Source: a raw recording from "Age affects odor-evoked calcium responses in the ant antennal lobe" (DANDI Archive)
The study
The authors image calcium in the antennal lobe of living clonal raider ants (Ooceraea biroi) to ask whether odour coding differs between young, nurse-like ants (about two weeks old) and older, forager-like ants (about two months old). Ants received one of five general odorants, one of two alarm pheromones, or paraffin oil solvent.

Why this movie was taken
It is one recording of many, not chosen for what it shows. A 60-day-old worker was given 48% 4-methyl-3-heptanone (alarm pheromone), triggered from 2.4 to 7.4 s. GCaMP6s is in Orco-positive olfactory sensory neurons, whose axons end in the glomeruli. Right antennal lobe; up is lateral, right anterior, but the picture may be rotated or mirrored. Two-photon; top row, mean of 4 planes 25-70 µm deep; bottom row, mean of 4 planes 85-130 µm deep. Left, fluorescence; right, dF/F against the first 3 volumes (dark grey none, brighter a rise, black a fall). 40 volumes, 1.21 s apart, 0-47.18 s; 0.385 µm per pixel. Only 8 of 33 planes are used, so other glomeruli are missed. Planes were aligned in x and y only: depth shifts can cause flicker or lobe-wide mottling, and bleaching slow dimming.

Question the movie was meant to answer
Does calcium in this older ant's antennal lobe change around the pheromone stimulus, and if so where, when and for how long?

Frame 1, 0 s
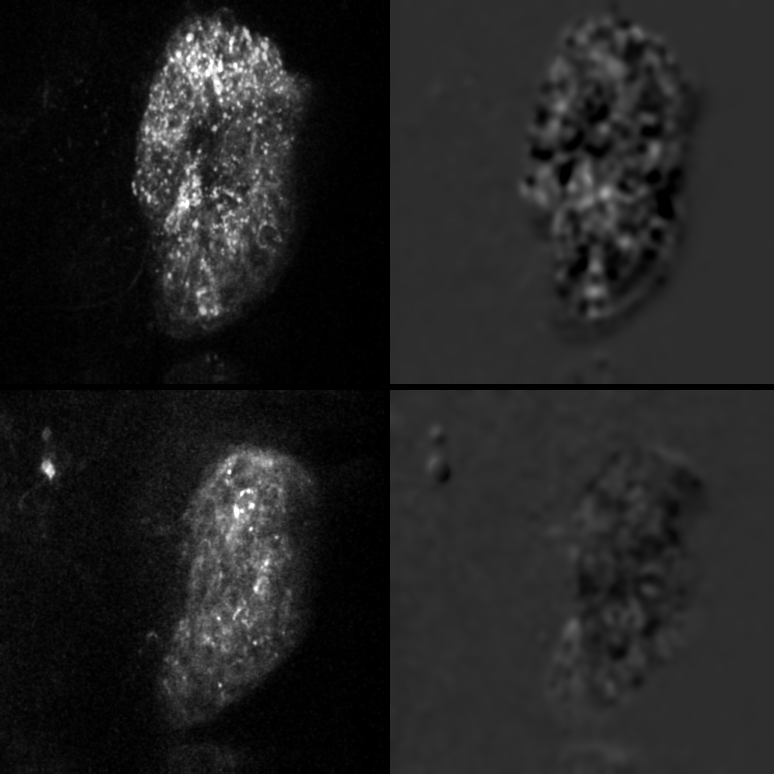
The olfactory sensory neurons of the antenna are at rest, before the pheromone arrives. Each sends an axon into the antennal lobe, where axons sharing a receptor type generally converge on one glomerulus and synapse onto projection neurons and local interneurons. Odour binding to a receptor paired with Orco depolarises the neuron; spikes reach its terminals, calcium enters, and transmitter is released. GCaMP6s here reports that presynaptic calcium, not the activity of the downstream neurons. In earlier work on this species, alarm pheromones excited only a few of its roughly 500 glomeruli, so a local response is likely; the test is whether this holds in a 60-day-old, forager-like ant.

Resting GCaMP6s already outlines the axon-filled neuropil. Shallow planes hold dense bright puncta, probably axon bundles and terminals, around a dimmer core; deeper planes are more diffuse, with a few bright spots and rings. Brightness mixes expression, axon density and resting calcium, so it does not by itself mark active glomeruli. The dF/F shows fine, intermingled rises and falls, strongest in the shallow planes, and no glomerulus-sized rise stands out. Since this volume belongs to its own baseline, that mottling most likely reflects slight tissue movement rather than spontaneous firing.

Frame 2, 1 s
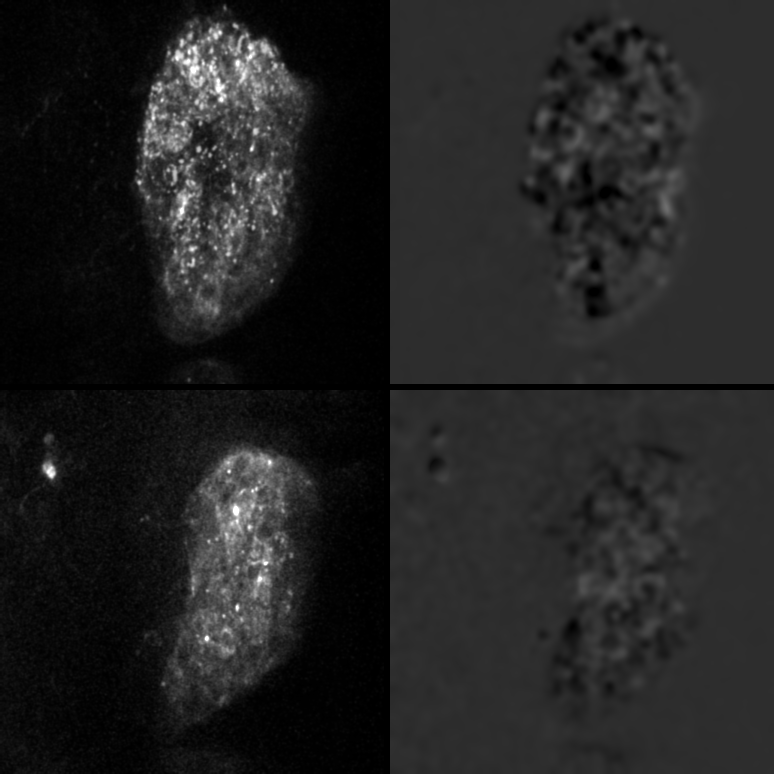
The sensory neurons still show no odour response, as expected before the pheromone is triggered. What changed is probably which axons and terminals lie in the imaged planes. In the shallow neuropil many bright puncta have been replaced by others, and small ring-like profiles now show near one edge where there were none, while the lobe's outline barely moves. That fits the brain shifting slightly in depth, perhaps from haemolymph pulsation or muscle movement in the living ant.

The dF/F supports this: the chain of rises at the lobe's narrow end has become a fall, and a fall along the opposite flank has become a weak rise. Both volumes contribute to the baseline, so such reversals are partly built in. Spontaneous firing could contribute, but a glomerulus whose axons fired together should brighten as a unit, and none clearly does. The pheromone response must therefore outlast and exceed this flicker to be believable.

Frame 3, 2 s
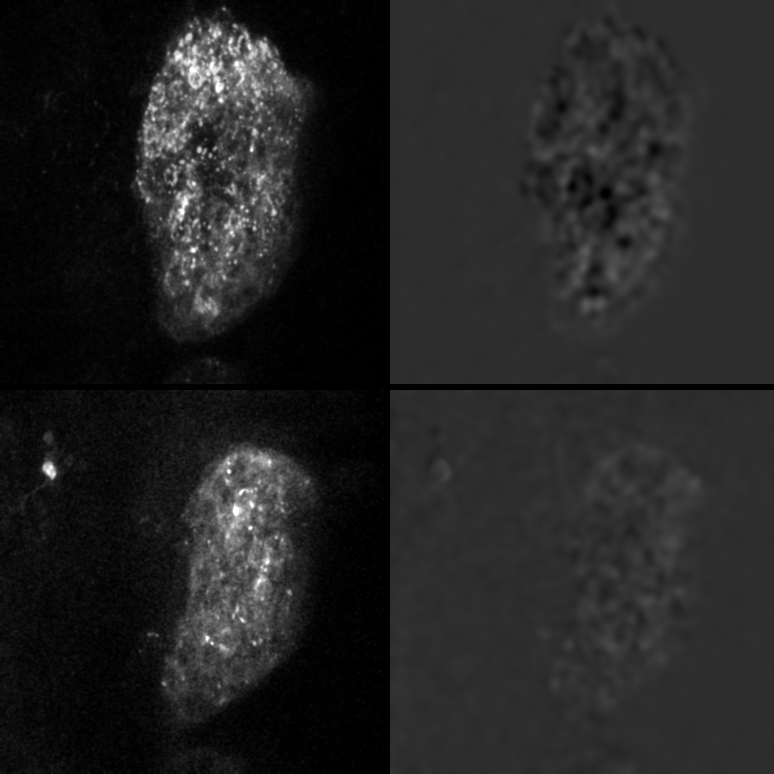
The sensory neurons still show no convincing pheromone response. This volume sits right at the trigger, and the odour must still travel to the antenna, bind receptors and drive spikes to the terminals before presynaptic calcium can rise. The lobe is in fact quieter than a second ago: the shallow mottling has weakened and the deeper neuropil is nearly flat. At the narrow end the chain of falls has mostly broken up, leaving a small paired rise at its tip, in the same region that has already swung both ways, so renewed tissue shift explains it better than a glomerulus switching on. More ring-like profiles among the shallow axons near the broad end also suggest a slightly different depth.

The shallow core has stayed low for two volumes, most simply because the first volume was brighter there, not because its axons are inhibited. This volume completes the baseline, so any very early response falling within it would be slightly underestimated later.

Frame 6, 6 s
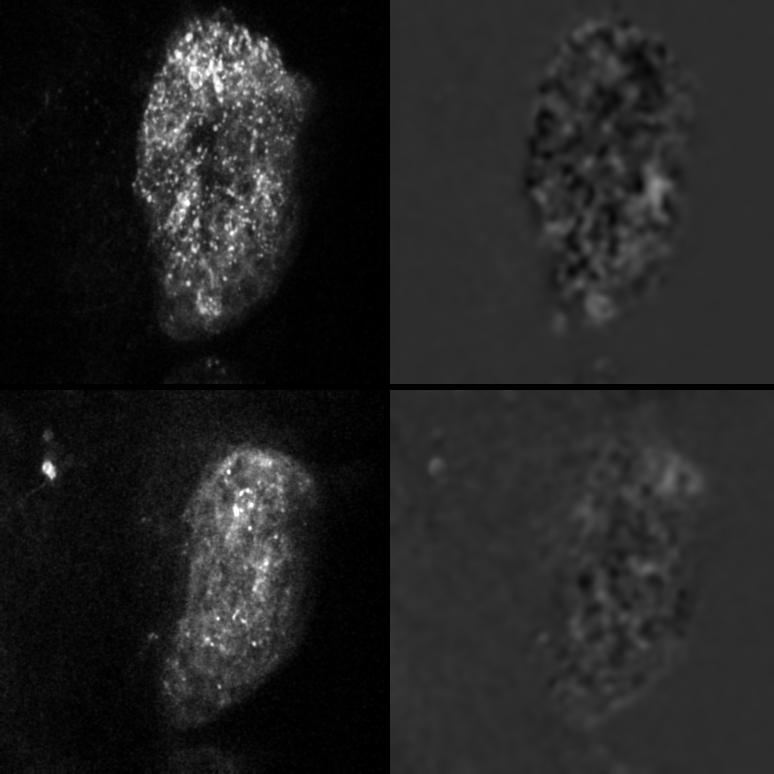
A small subset of sensory neuron terminals now appears to be responding to the alarm pheromone. In the shallow neuropil, a compact patch along one flank, opposite the dim core, emerges about 2.4 s after the trigger and is stronger a volume later. In the deeper neuropil, a paired patch at the corner of the broad end, only faintly raised at the trigger, strengthens over the same volumes. Coherent, growing rises fit axons of shared receptor type firing together and loading their terminals with calcium; the delay probably includes odour delivery as well as GCaMP6s kinetics.

The narrow-end patch has stayed raised, which weakens my earlier reading of pure tissue shift, but it preceded the odour and shrank midway, so it remains uncertain. Elsewhere, the mottling has deepened without forming glomerulus-sized rises, and the bright cell-like body outside the lobe shows shifting edge signals, so movement continues. Persistence will test these candidates.

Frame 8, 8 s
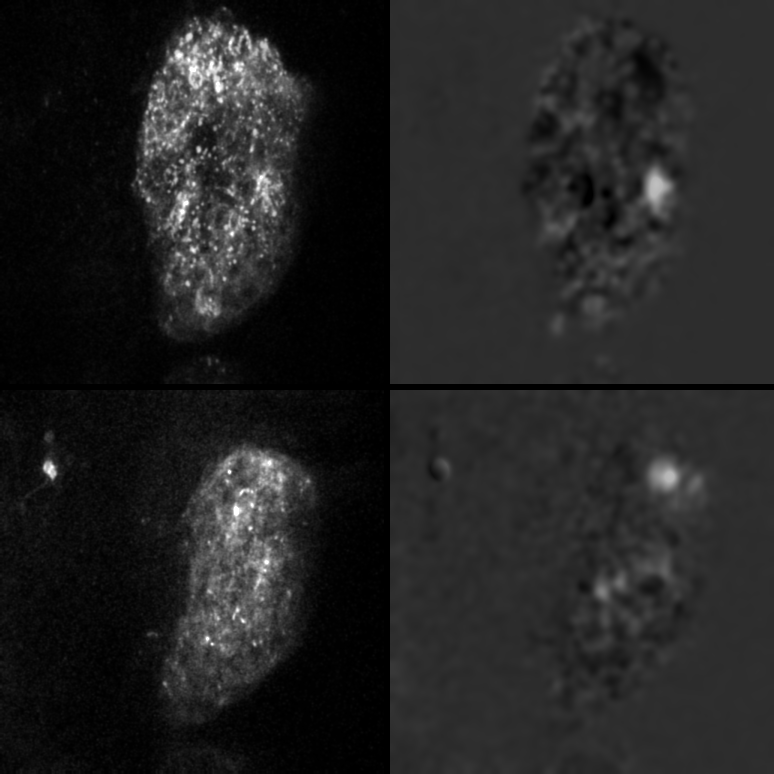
The alarm pheromone is now driving strong presynaptic calcium in at least two small sites, which makes the earlier candidates convincing. In the shallow flank patch, the sensory terminals brighten with each volume, and the rise is now visible in raw fluorescence too. In the deeper corner pair, one partner becomes a compact, round, glomerulus-like spot while the other stays weak. The two sites are well separated, so probably at least two receptor types are engaged, the weak partner perhaps being a third glomerulus.

Calcium is still climbing about a second after the trigger closed, probably because odour lingers at the antenna, spiking outlasts it, and GCaMP6s reports slowly.

The narrow-end patch fades while these grow, so it is probably not a pheromone response. A faint patchy rise in the mid-deep neuropil remains uncertain. The cell-like body outside the lobe now shows paired rising and falling edges, a sign of movement, as the deeper falls near the shallow core may be; they do not establish inhibition.

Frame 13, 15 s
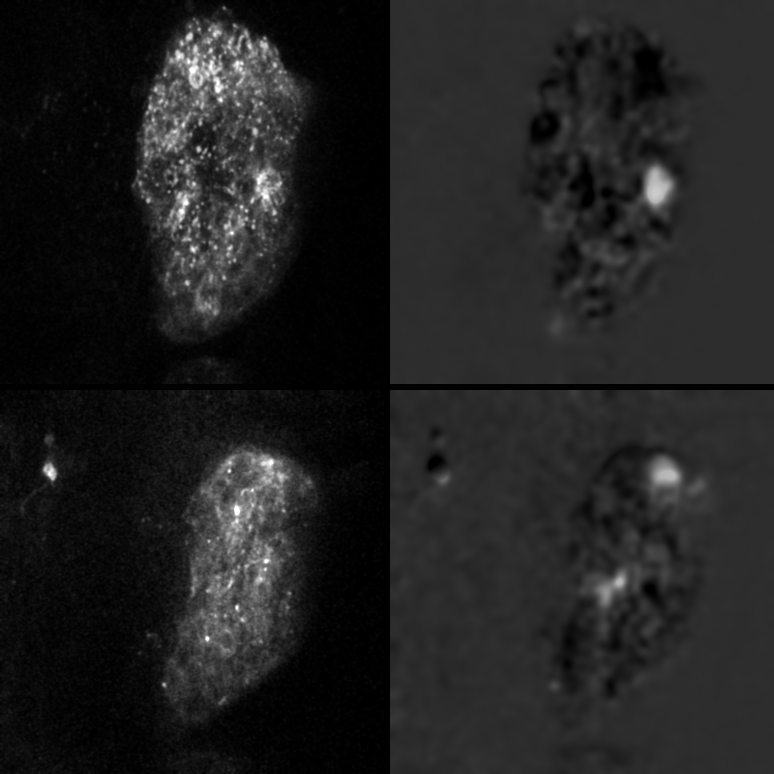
The responding sensory terminals hold their calcium high more than 7 s after the trigger closed. The shallow flank site stays bright in every volume and ends rounder and at least as strong, its puncta now standing out in raw fluorescence. The deep corner glomerulus levels off by about 10-11 s and then softens only slightly, its weak partner somewhat more. GCaMP6s decay alone would probably have dimmed both sites clearly by now, so the axons are probably still firing, perhaps because the pheromone lingers at the antenna or their response adapts little.

The mid-deep patch has persisted and condensed into a small two-lobed spot, making it a better candidate for a third site. However, it sharpens most in the last volume, just as much of the deep neuropil falls and its puncta change, so a depth shift may contribute. The cell-like body outside the lobe keeps its paired falling and rising edges, consistent with a lasting displacement. No activity spreads to neighbouring glomeruli.

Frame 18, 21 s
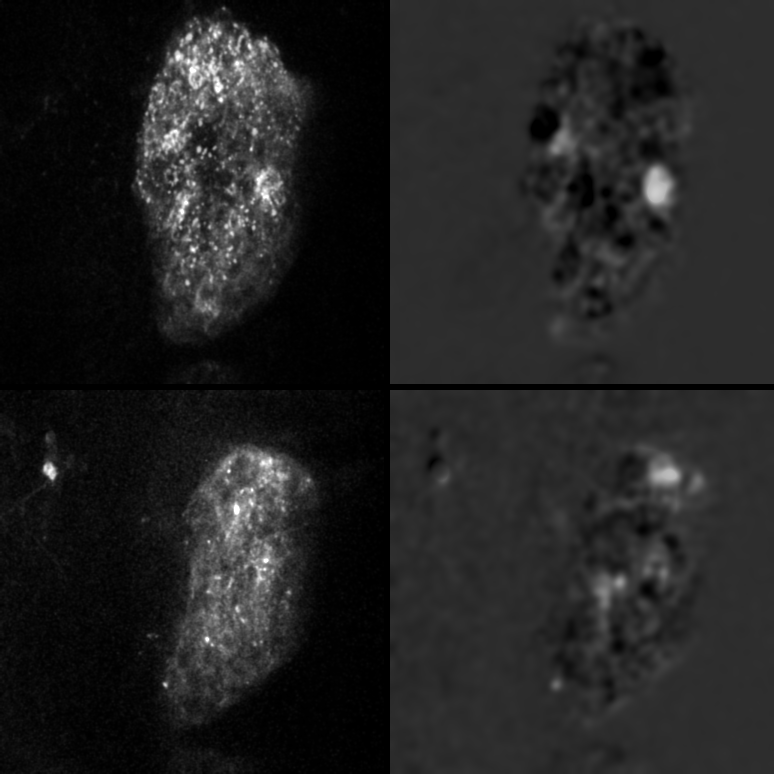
The terminals at the two main sites still hold raised calcium about 13 s after the trigger closed. The shallow flank site stays near its plateau, while the deep corner glomerulus softens and flattens slightly, so calcium there may be starting to decline. That slow course favours continued firing, with lingering pheromone still a likely cause. The corner's weak partner has recovered rather than faded, though a small change in depth could do this.

A new event begins on the opposite flank of the shallow neuropil. A compact clump of axonal puncta brightens stepwise from about 18 s to roughly 40% above baseline at 21 s, and in raw fluorescence it sits at the end of a thin, bright axon-like strand. The surrounding puncta stay almost unchanged, so this looks like calcium rising in a small group of sensory axons rather than tissue shift. It starts about 11 s after the trigger closed, so it could be a late response or a spontaneous burst unrelated to the odour. A deepening fall lies right beside it.

The cell-like body outside the lobe nearly loses its paired edges around 18 s before they partly return, so its displacement was not lasting. Both main sites stay bright throughout, which argues against movement as their source. The mid-deep patch persists but weakens and stretches toward the narrow end, so its identity stays uncertain.

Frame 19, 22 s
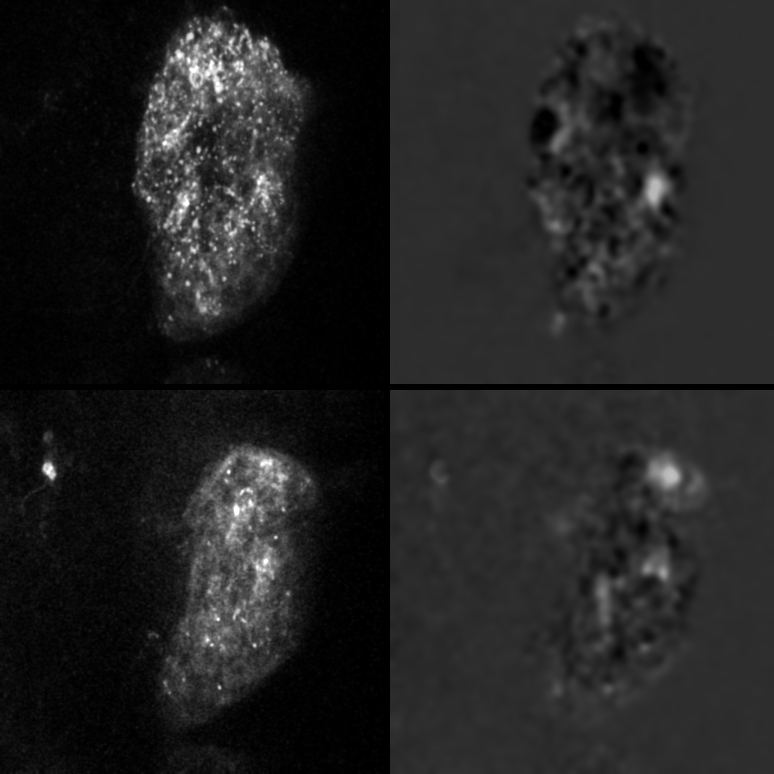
The shallow flank site loses about a quarter of its rise in a single volume, shrinking to a narrower core and dimming in raw fluorescence, while deeper neuropil almost directly beneath it brightens. Such an exchange, abrupt after a long plateau, most likely reflects the glomerulus moving partly out of the shallow planes and into the deeper ones rather than terminals clearing calcium. Other structures change at the same time: many shallow puncta are replaced, and the cell-like body outside the lobe now shows its thin process and a faint rim instead of paired edges.

The deep corner glomerulus stays strong and looks rounder, so the response persists about 14 s after the trigger closed. Its weak partner spreads into a faint ring.

The opposite-flank clump thins a little beside its fall, but it remains clearly raised, and in raw fluorescence both the puncta and the strand leading to them stay bright. Because it outlasts a change of position, an active group of axons explains it better than tissue shift alone. The mid-deep patch is reduced to a weak streak and remains doubtful.

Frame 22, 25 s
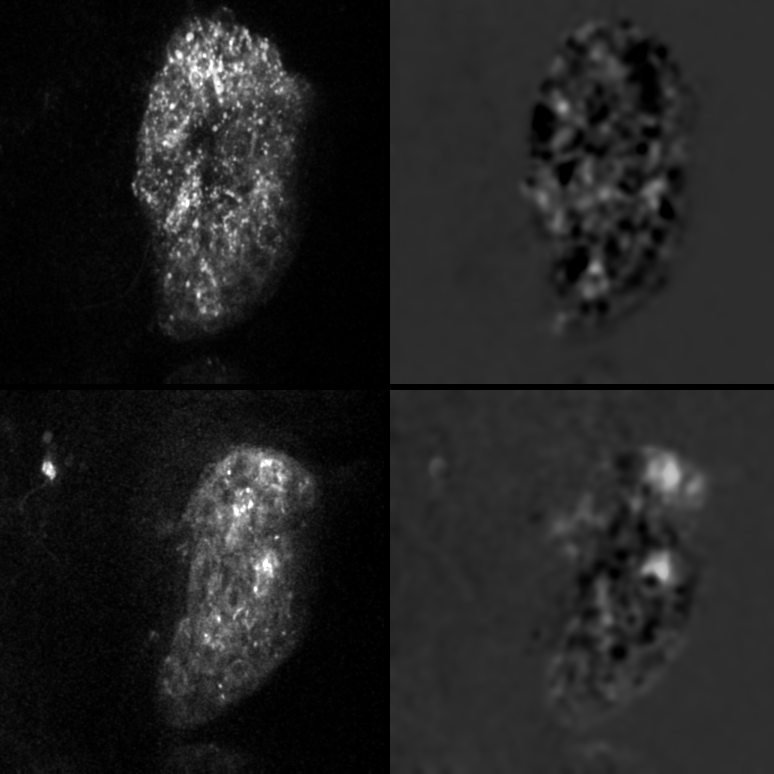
The flank glomerulus's terminals still hold high calcium; what moves is the glomerulus relative to the imaged planes. Its shallow signal weakens at 23 s, returns almost to its plateau at 24 s and falls to less than a third of it at 25 s, while the deeper spot beneath it does the reverse and is now strong in raw fluorescence too. Calcium in terminals could not plausibly clear and refill this way, so probably one responding glomerulus spans both depth ranges and the brain is shifting in depth.

The shallow falls near the narrow end deepen in the same volumes as the shift, so they need not mean inhibition.

The deep corner glomerulus stays active about 18 s after the trigger closed. Its partner brightens again at 25 s, probably partly through the same shift. The mid-deep streak stays weak.

The opposite-flank clump of axonal puncta is also still active. When the tissue is back in place at 24 s it is again nearly 40% above baseline, and it weakens when the tissue is displaced at 25 s. It is smaller than the two main sites and began long after the odour pulse, so whether the pheromone drives it is unknown.

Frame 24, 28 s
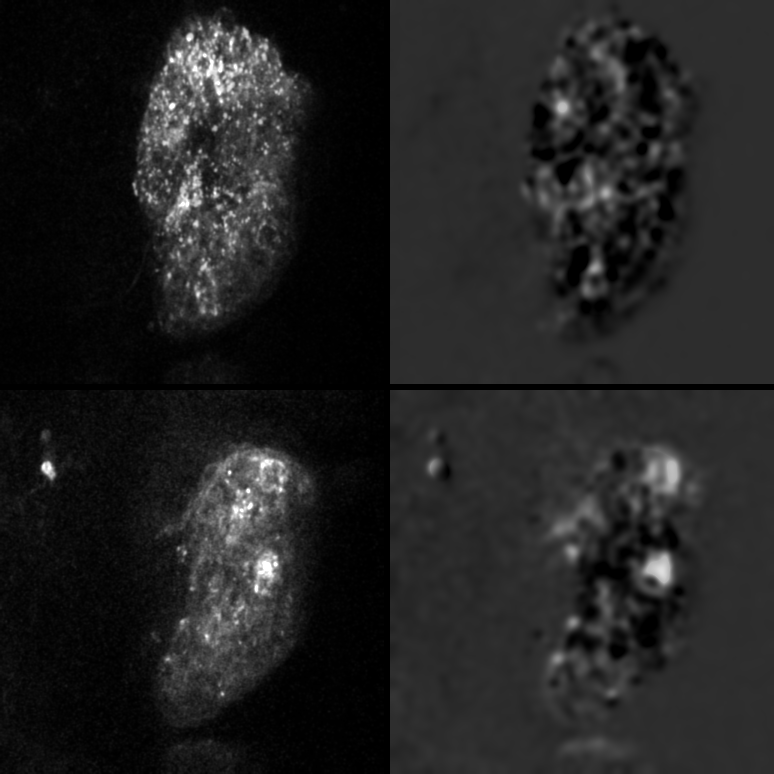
The flank glomerulus's sensory terminals remain loaded with calcium about 20 s after the trigger closed, and they now lie mainly within the deeper sampled planes. There the spot grows fuller and rounder and its raw puncta brighten, while its shallow counterpart has practically gone, which extends the evidence for one glomerulus moving in depth rather than a new response. The shallow puncta closely resemble those of the very first volume, before the odour, yet the deep flank spot is about twice as bright as it was then, so the rise cannot be explained by position alone.

The deep corner glomerulus also stays active. It divides into two parallel streaks and its outer partner weakens, but its brightest part hardly dims, so the same displacement probably exposes a different level of the glomerulus. The cell-like body outside the lobe regains paired rising and falling edges at the same moment, and small rises appear along the deep lobe's margin, which also fit movement.

In the shallow opposite flank, the active clump nearly disappears with the displacement, while a separate single punctum brightens nearby, more likely a shifting axon than a response. The mid-deep streak remains weak.

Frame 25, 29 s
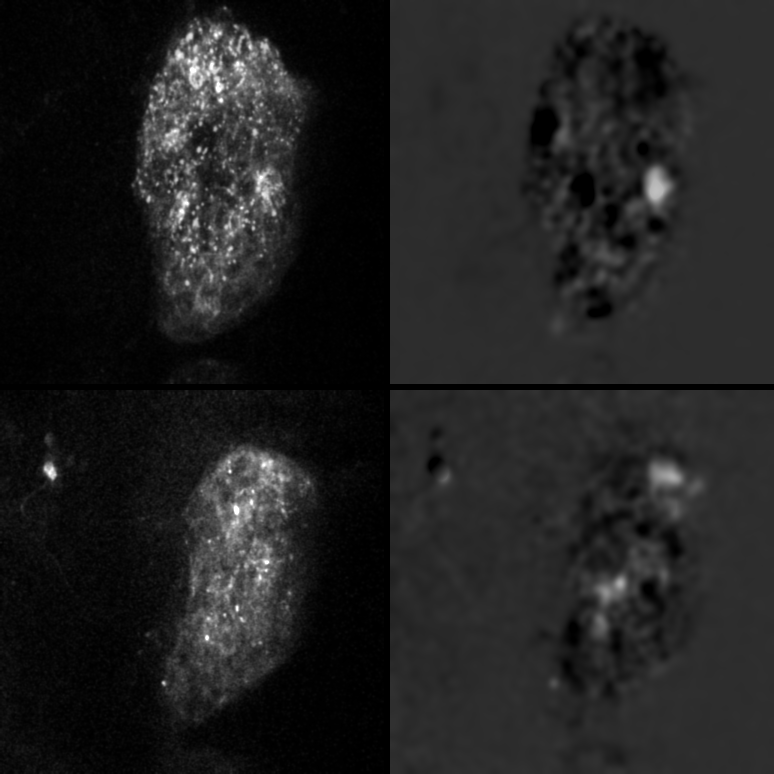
The flank glomerulus's sensory terminals still hold high calcium about 22 s after the trigger closed, and the tissue has moved back so that they lie in the shallow planes again. The shallow site returns at nearly full strength in a single volume, in raw fluorescence too, while its deeper counterpart disappears. This renewed exchange strongly supports one persistently active glomerulus shifting in depth.

The deep corner glomerulus remains active, its two streaks merging into one compact patch and its outer partner faintly returning. The streaks therefore probably reflected displacement. The patch is about a fifth weaker than when the tissue last lay in this position at 24 s, so calcium there may be starting to fall.

The opposite-flank clump of axonal puncta reappears at about half its earlier height, so its activity has outlasted the displacement but is probably waning. The single punctum near it and the rises along the deep margin vanish, and the cell-like body's paired edges reverse, all favouring movement for those signals. The mid-deep streak strengthens near its earlier position. That recurrence makes a weak third site more plausible, but its dependence on depth keeps it uncertain.

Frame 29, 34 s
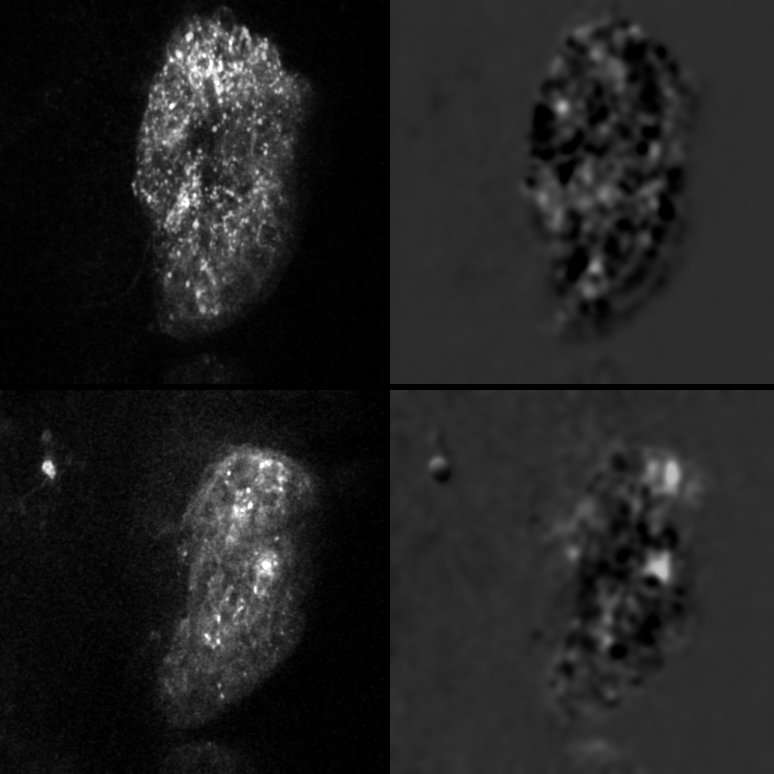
The flank glomerulus's sensory terminals remain loaded with calcium about 26 s after the trigger closed. From 29 to 33 s the tissue holds nearly still and the shallow site keeps an almost constant size and brightness, only slightly below its level at 15-21 s, so this is a true plateau: firing probably continues, whether from lingering pheromone or slow adaptation of the receptor neurons. At 34 s the shallow signal vanishes in one volume as a bright spot reappears beneath it in the deeper planes, in raw fluorescence too. This exchange again fits one active glomerulus shifting in depth.

The deep corner glomerulus holds steady while the tissue is still, then splits into parallel streaks at 34 s, one of them bright. The same pattern accompanied the displacement at 28 s, so it probably exposes different parts of the glomerulus. In both positions the rise is modestly weaker than before 26 s, so calcium there is probably declining slowly.

The opposite-flank clump stays weakly raised through 33 s, well below its peak, and is lost with the displacement. The mid-deep patch fades to a faint streak by 33 s, before the jump, so a weak, waning response is possible, though small movements remain an alternative. The strong shallow mottling at 34 s appears with the shift and does not indicate widespread excitation or inhibition.

